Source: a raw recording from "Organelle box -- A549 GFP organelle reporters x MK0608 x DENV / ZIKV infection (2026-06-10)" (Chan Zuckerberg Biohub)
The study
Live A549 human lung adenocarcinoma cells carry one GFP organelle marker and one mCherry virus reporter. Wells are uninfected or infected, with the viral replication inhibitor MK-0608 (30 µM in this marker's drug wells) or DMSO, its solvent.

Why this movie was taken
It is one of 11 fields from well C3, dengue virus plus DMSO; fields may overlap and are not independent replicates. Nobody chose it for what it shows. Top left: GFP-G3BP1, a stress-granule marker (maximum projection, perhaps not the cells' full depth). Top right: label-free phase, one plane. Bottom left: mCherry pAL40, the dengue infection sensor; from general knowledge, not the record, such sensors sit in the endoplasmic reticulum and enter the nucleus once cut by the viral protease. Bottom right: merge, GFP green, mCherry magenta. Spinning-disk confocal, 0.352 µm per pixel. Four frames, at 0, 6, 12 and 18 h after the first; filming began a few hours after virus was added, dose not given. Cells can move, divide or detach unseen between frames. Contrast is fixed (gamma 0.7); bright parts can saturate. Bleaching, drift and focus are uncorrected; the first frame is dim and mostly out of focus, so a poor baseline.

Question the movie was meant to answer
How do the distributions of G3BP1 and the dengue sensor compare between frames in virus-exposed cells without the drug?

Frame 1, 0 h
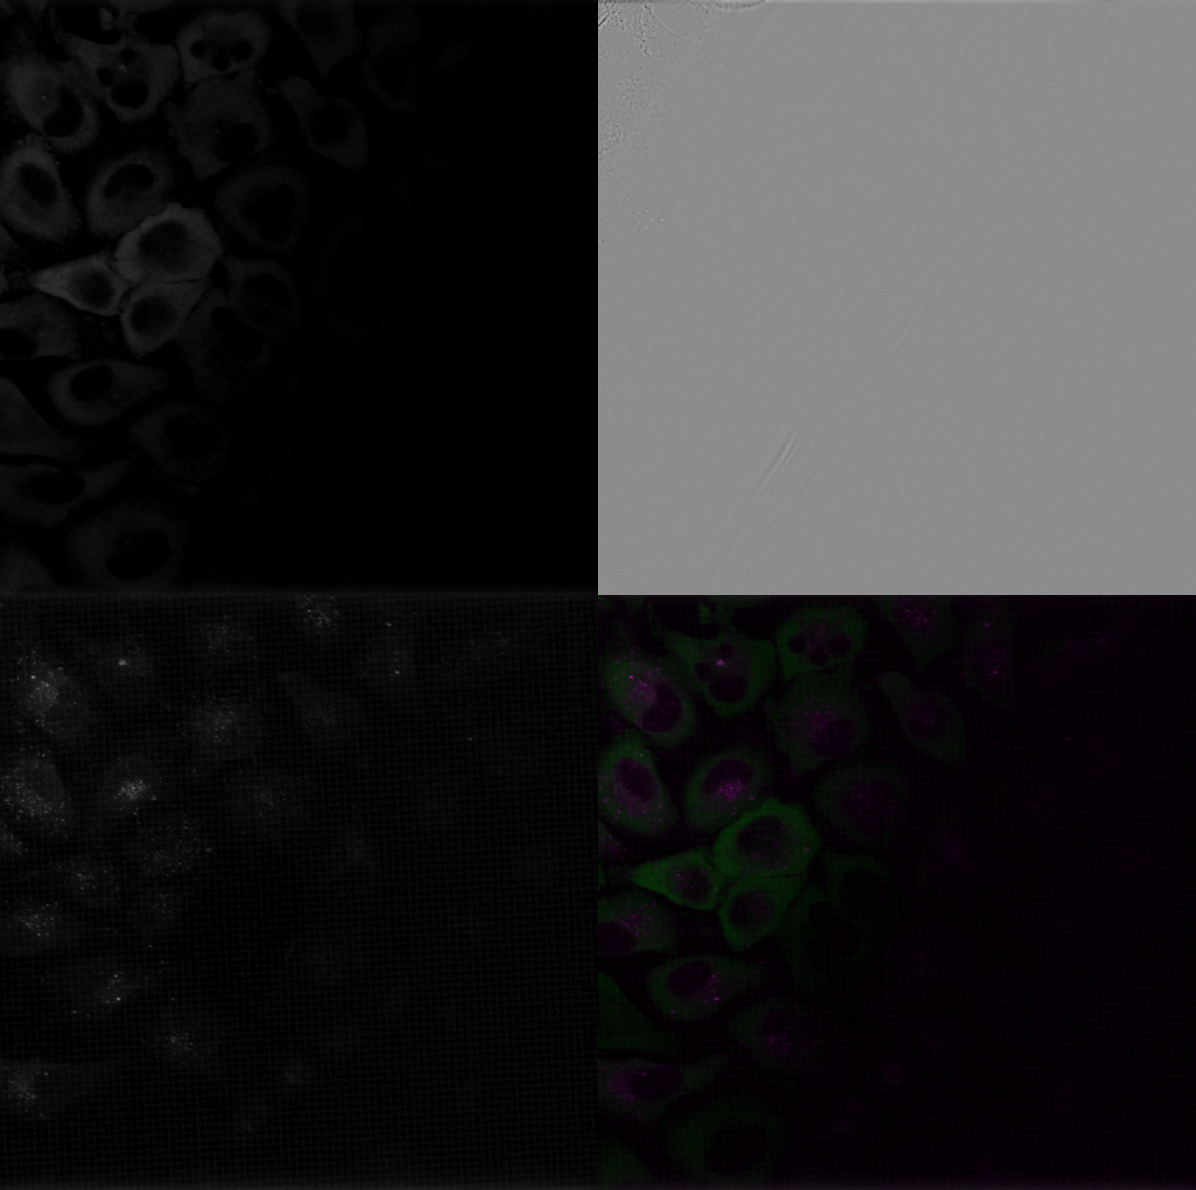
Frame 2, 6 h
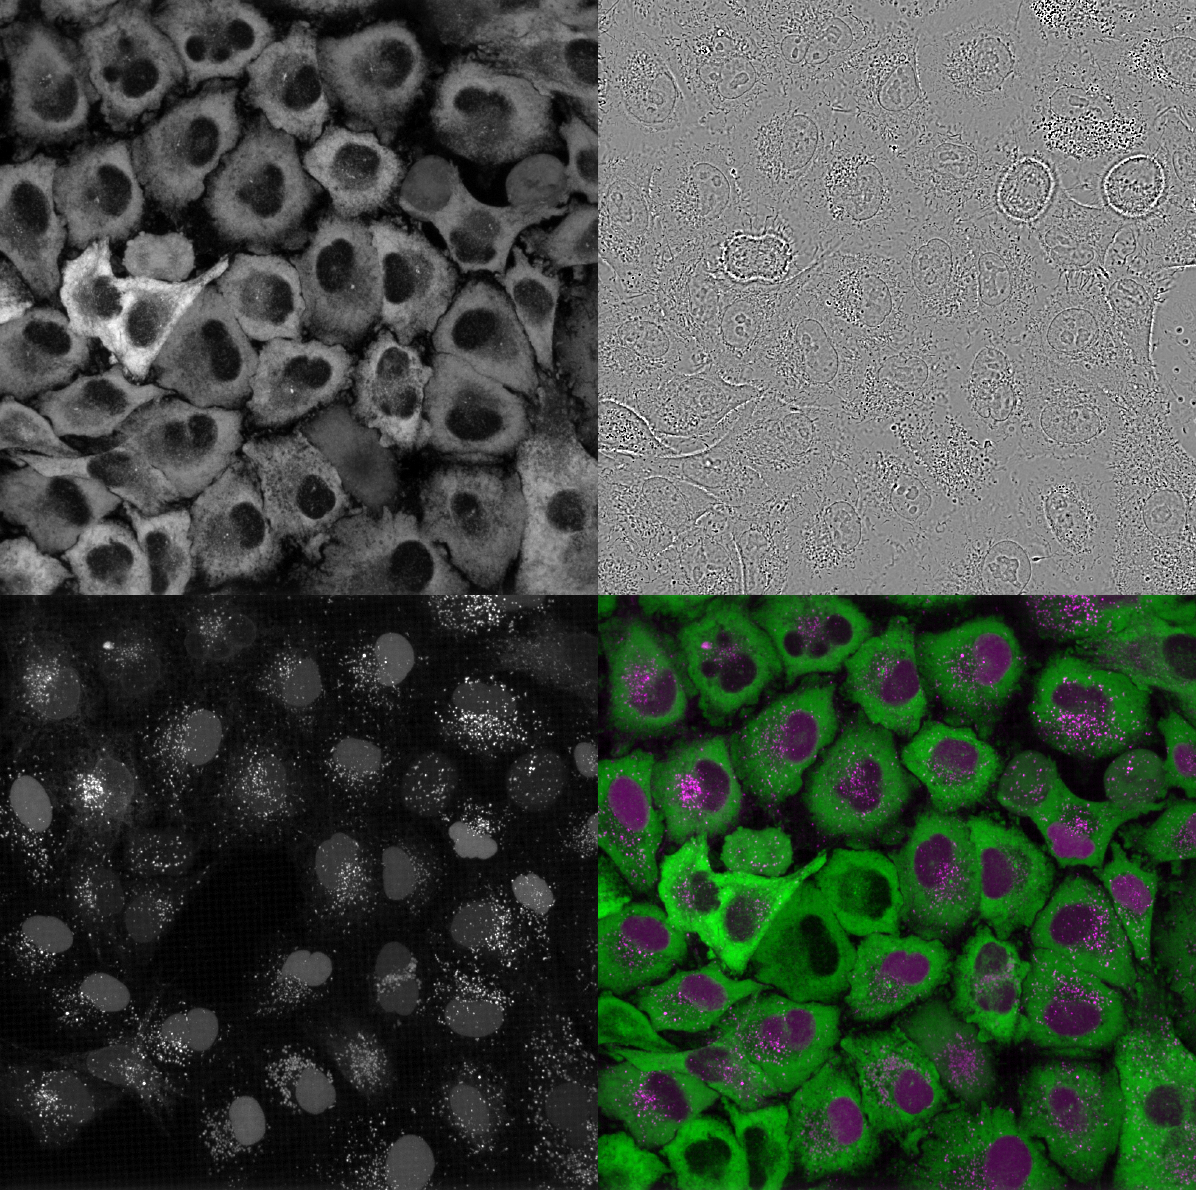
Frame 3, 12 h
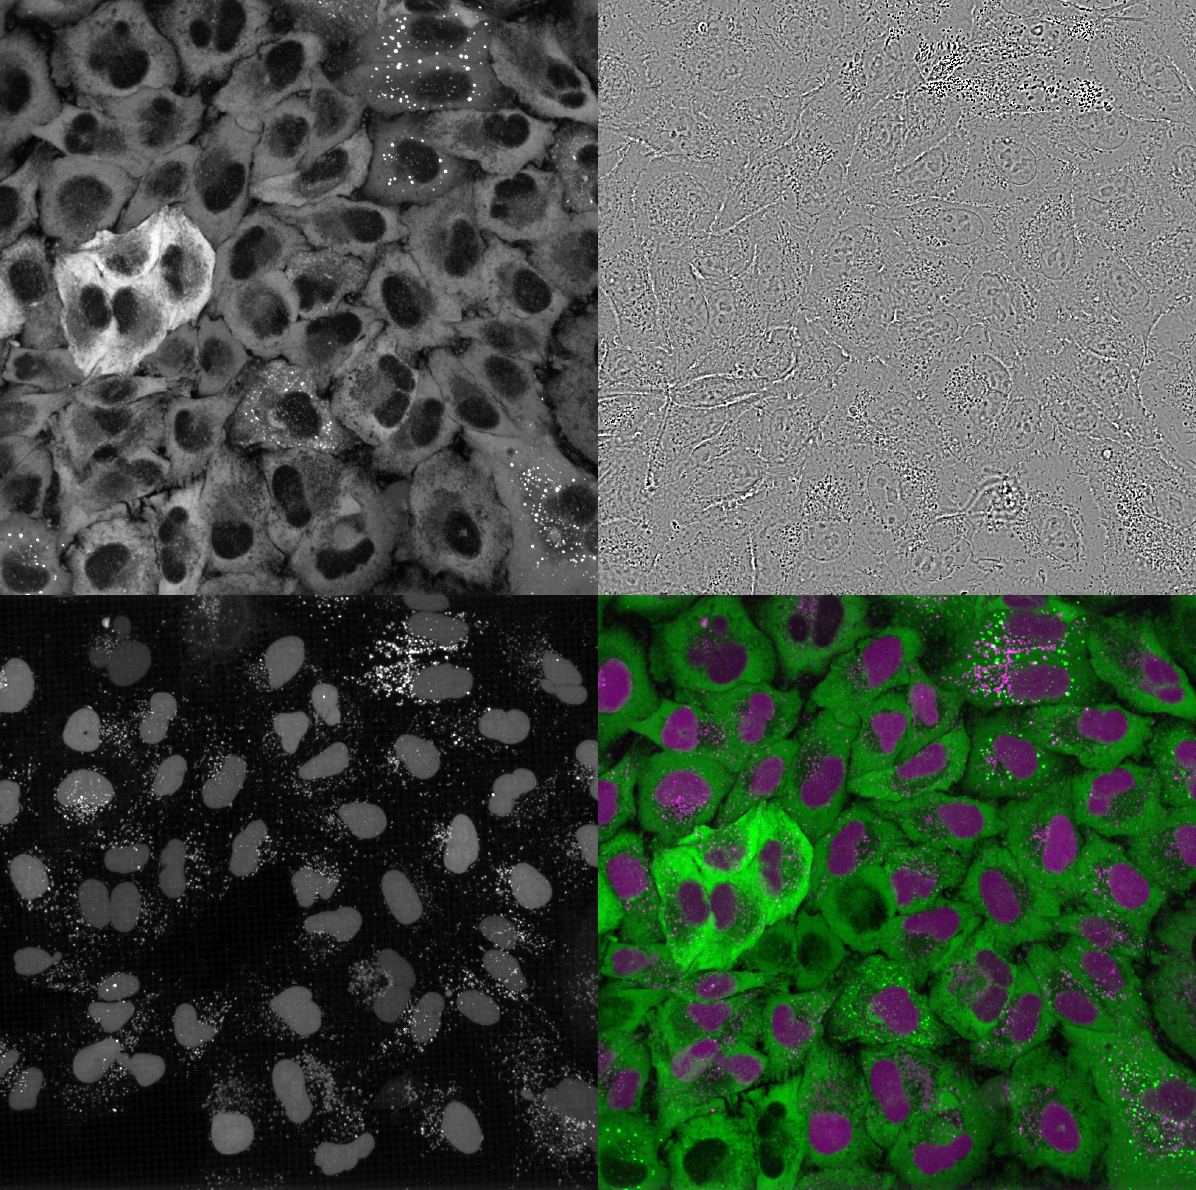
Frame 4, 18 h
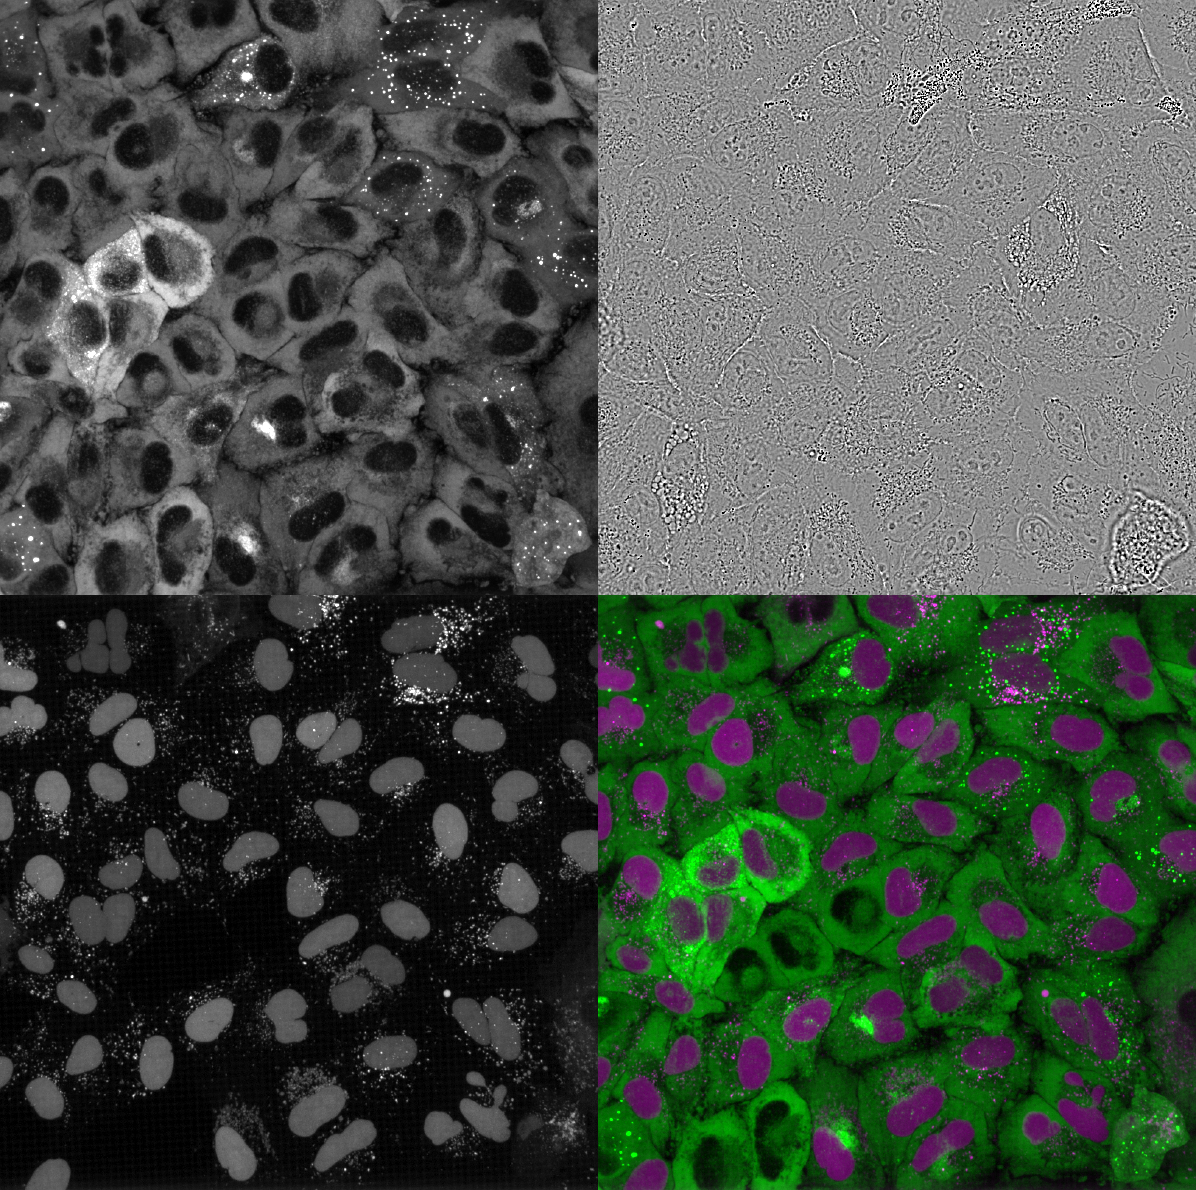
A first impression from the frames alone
Scattered G3BP1 granules may give way to a single perinuclear mass. Seen: what is probably the same central cell goes from many scattered foci with a faint crescent at the nucleus to one strong mass with few foci. At 18 h another cell shows both discrete foci and a dense mass beside the nucleus, as an intermediate would. Inference: granules may be transported along microtubules and coalesce, or dissolve and hand their G3BP1 to a new site. Cell identity across the 6 h gap is not certain.

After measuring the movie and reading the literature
Stress-protein clumps often appear without earlier granules
In dengue-exposed cells a stress-granule protein gathers in a clump beside the nucleus; one cell probably went from scattered granules to a clump, but at least 14 of 24 clumps lay in cells that showed no granules six hours earlier, so conversion of granules into clumps is not shown.

Limits first. Whether granule material enters the mass needs tracking or photoconversion; neither exists here. Frames are 6 h apart, so a short granule phase could be missed, and no marker identifies the mass.

What is seen. The central cell has scattered G3BP1 foci and a faint crescent at 12 h; at 18 h a cell in the same place has one bright mass and few foci. Position, sensor level, area and neighbours favour one cell, but the left neighbour's notched nucleus and sensor change, and its later speckling, would also fit a swap. I put identity at about 80%. Components above twice the cytoplasm fell from 31 to 9 and the largest grew from 19 to 243 pixels. Total bright signal rose by 7 to 52% by threshold, yet fell by about a quarter on a top-hat measure, so conservation is not established. The top cell shows foci and a mass together at 18 h but neither at 12 h; it does not show an order.

Setting. Small foci rise strongly in 4 of 4 dengue+DMSO fields, one well, and stay flat in the one uninfected and one drug field. The drug field has about one granular cell per frame, so granules alone are not specific. Masses are judged by eye, because the detector also flagged bright cells in both controls.

Do granules become masses? Of 24 masses or dense clusters at 18 h, one had a granular, mass-free precursor, two already had both structures, 14 had neither at 12 h, five had no granules nearby but a poor nuclear match, and two are ambiguous. Of 16 granular places, three gained a mass or crescent (two weakly), five stayed granular, three lost granules without a mass, and five are ambiguous. Three of 11 scorable is not negligible, so a minority route remains possible. As a general sequence the claim is not supported: visible granules were not needed at the preceding frame in at least 14 of 24.

Explanation, inferred. Two G3BP1 assemblies probably arise side by side: scattered stress granules or RNase L bodies, and a perinuclear deposit, perhaps at viral replication membranes. Nearest opened paper: G3BP1 colocalises with Zika dsRNA in fixed Huh7 cells. G3BP1-containing RNase L bodies are known in A549 and G3BP1 puncta with dengue RNA in HuH-7. What is left is the live timing in this one well.

Artefacts. A maximum projection could merge granules at different depths; this is open for loose clusters and unlikely for solid masses. Saturation distorts brightness only.

Verdict: the images are real, cell identity is probable, and conversion is unproven. Imaging every 2 to 5 min would settle it.

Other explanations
1. Granules move inward and coalesce: about 12% as a general route. For: 3 of 11 scorable granular places gained a mass; two cells kept a mass as granules thinned; C3_13 near 220,506 has a juxtanuclear cluster beside granules. Against: 14 of 24 masses had no granules or mass at 12 h; crescent and granules already coexist in the central cell.
2. Granules dissolve and the mass recruits G3BP1: about 15% as a general route. Cytoplasmic GFP also falls, so the soluble pool could supply it. Not separable from 1.
3. A brief granule phase within the 6 h gap precedes most masses: cannot be tested with these frames; it would revive 1 or 2 and is included in their probabilities.
4. Central cells at 12 and 18 h differ: about 20% (nuclear notch, speckling and sensor change of the left neighbour fit a swap).
5. Projection, crowding or saturation: about 5% for the masses as a whole. A maximum projection can merge granules at different depths into one patch or make foci and mass look coplanar, and this is not excluded for loose clusters; solid masses many times a granule's area recur in flat cells. Saturation affects brightness, not presence. No averaging over time was used.
6. Aggresome or GFP-tag aggregate: about 8%; no marker excludes it.

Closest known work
Nearest: PMC6613768 (opened passages). Zika in Huh7, fixed at one day: diffuse G3BP1 becomes strongly colocalised with dsRNA, partly with NS5 (the Fig. 5 caption suggests it shows this); about 10% of infected cells have stress-granule foci. Same: G3BP1 gathered at replication sites. Differs: other virus and cell line, fixed. Left as new: live dengue-exposed A549 cells at 6 h spacing, with masses in cells lacking earlier granules, and one probable granule-to-mass cell.
PMC4081823 (opened passages): DENV-2, HuH-7, fixed at 24 h; slight granule induction; G3BP1 colocalises with viral RNA in puncta. No mass sequence in the passages read.
PMC10830107 (opened passages): A549 RNase L-induced bodies contain G3BP1 and are smaller and rounder than stress granules; in SARS-CoV-2, translation block moves viral RNA from perinuclear organelle to dispersed G3BP1 condensates, the opposite direction.
PMC13336449 (opened passages): ZIKV/DENV in A549; perinuclear dsRNA/E compartments and RNase L bodies.
PMC13387004 (abstract only): HCV; G3BP1 recruited to lipid droplets still forms stress granules, so two pools.
PMC12282152 (abstract only): arterivirus recruits G3BP1 to replication sites without stress granules.

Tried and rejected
Automatic mass counting failed: three detectors also flagged GFP-bright cell edges. The last gave 'large objects' at 6/12/18 h of 7/3/9, 7/9/12, 6/8/17 and 9/5/17 in dengue+DMSO, but also 4/8/9 uninfected and 10/7/7 drug, so it does not itself show masses to be infection-specific. One drug-field object (178,280 at 6 h, 318 px) is compact, bright and next to nuclei; it looks like a bright cell fragment but was not resolved. Uninfected cells often have tiny perinuclear spots. Small objects, same detector: dengue+DMSO 7/158/212, 11/32/379, 13/93/312, 10/95/297; uninfected 13/7/15; drug 35/34/27. Frame 1 was not used (dim, out of focus).

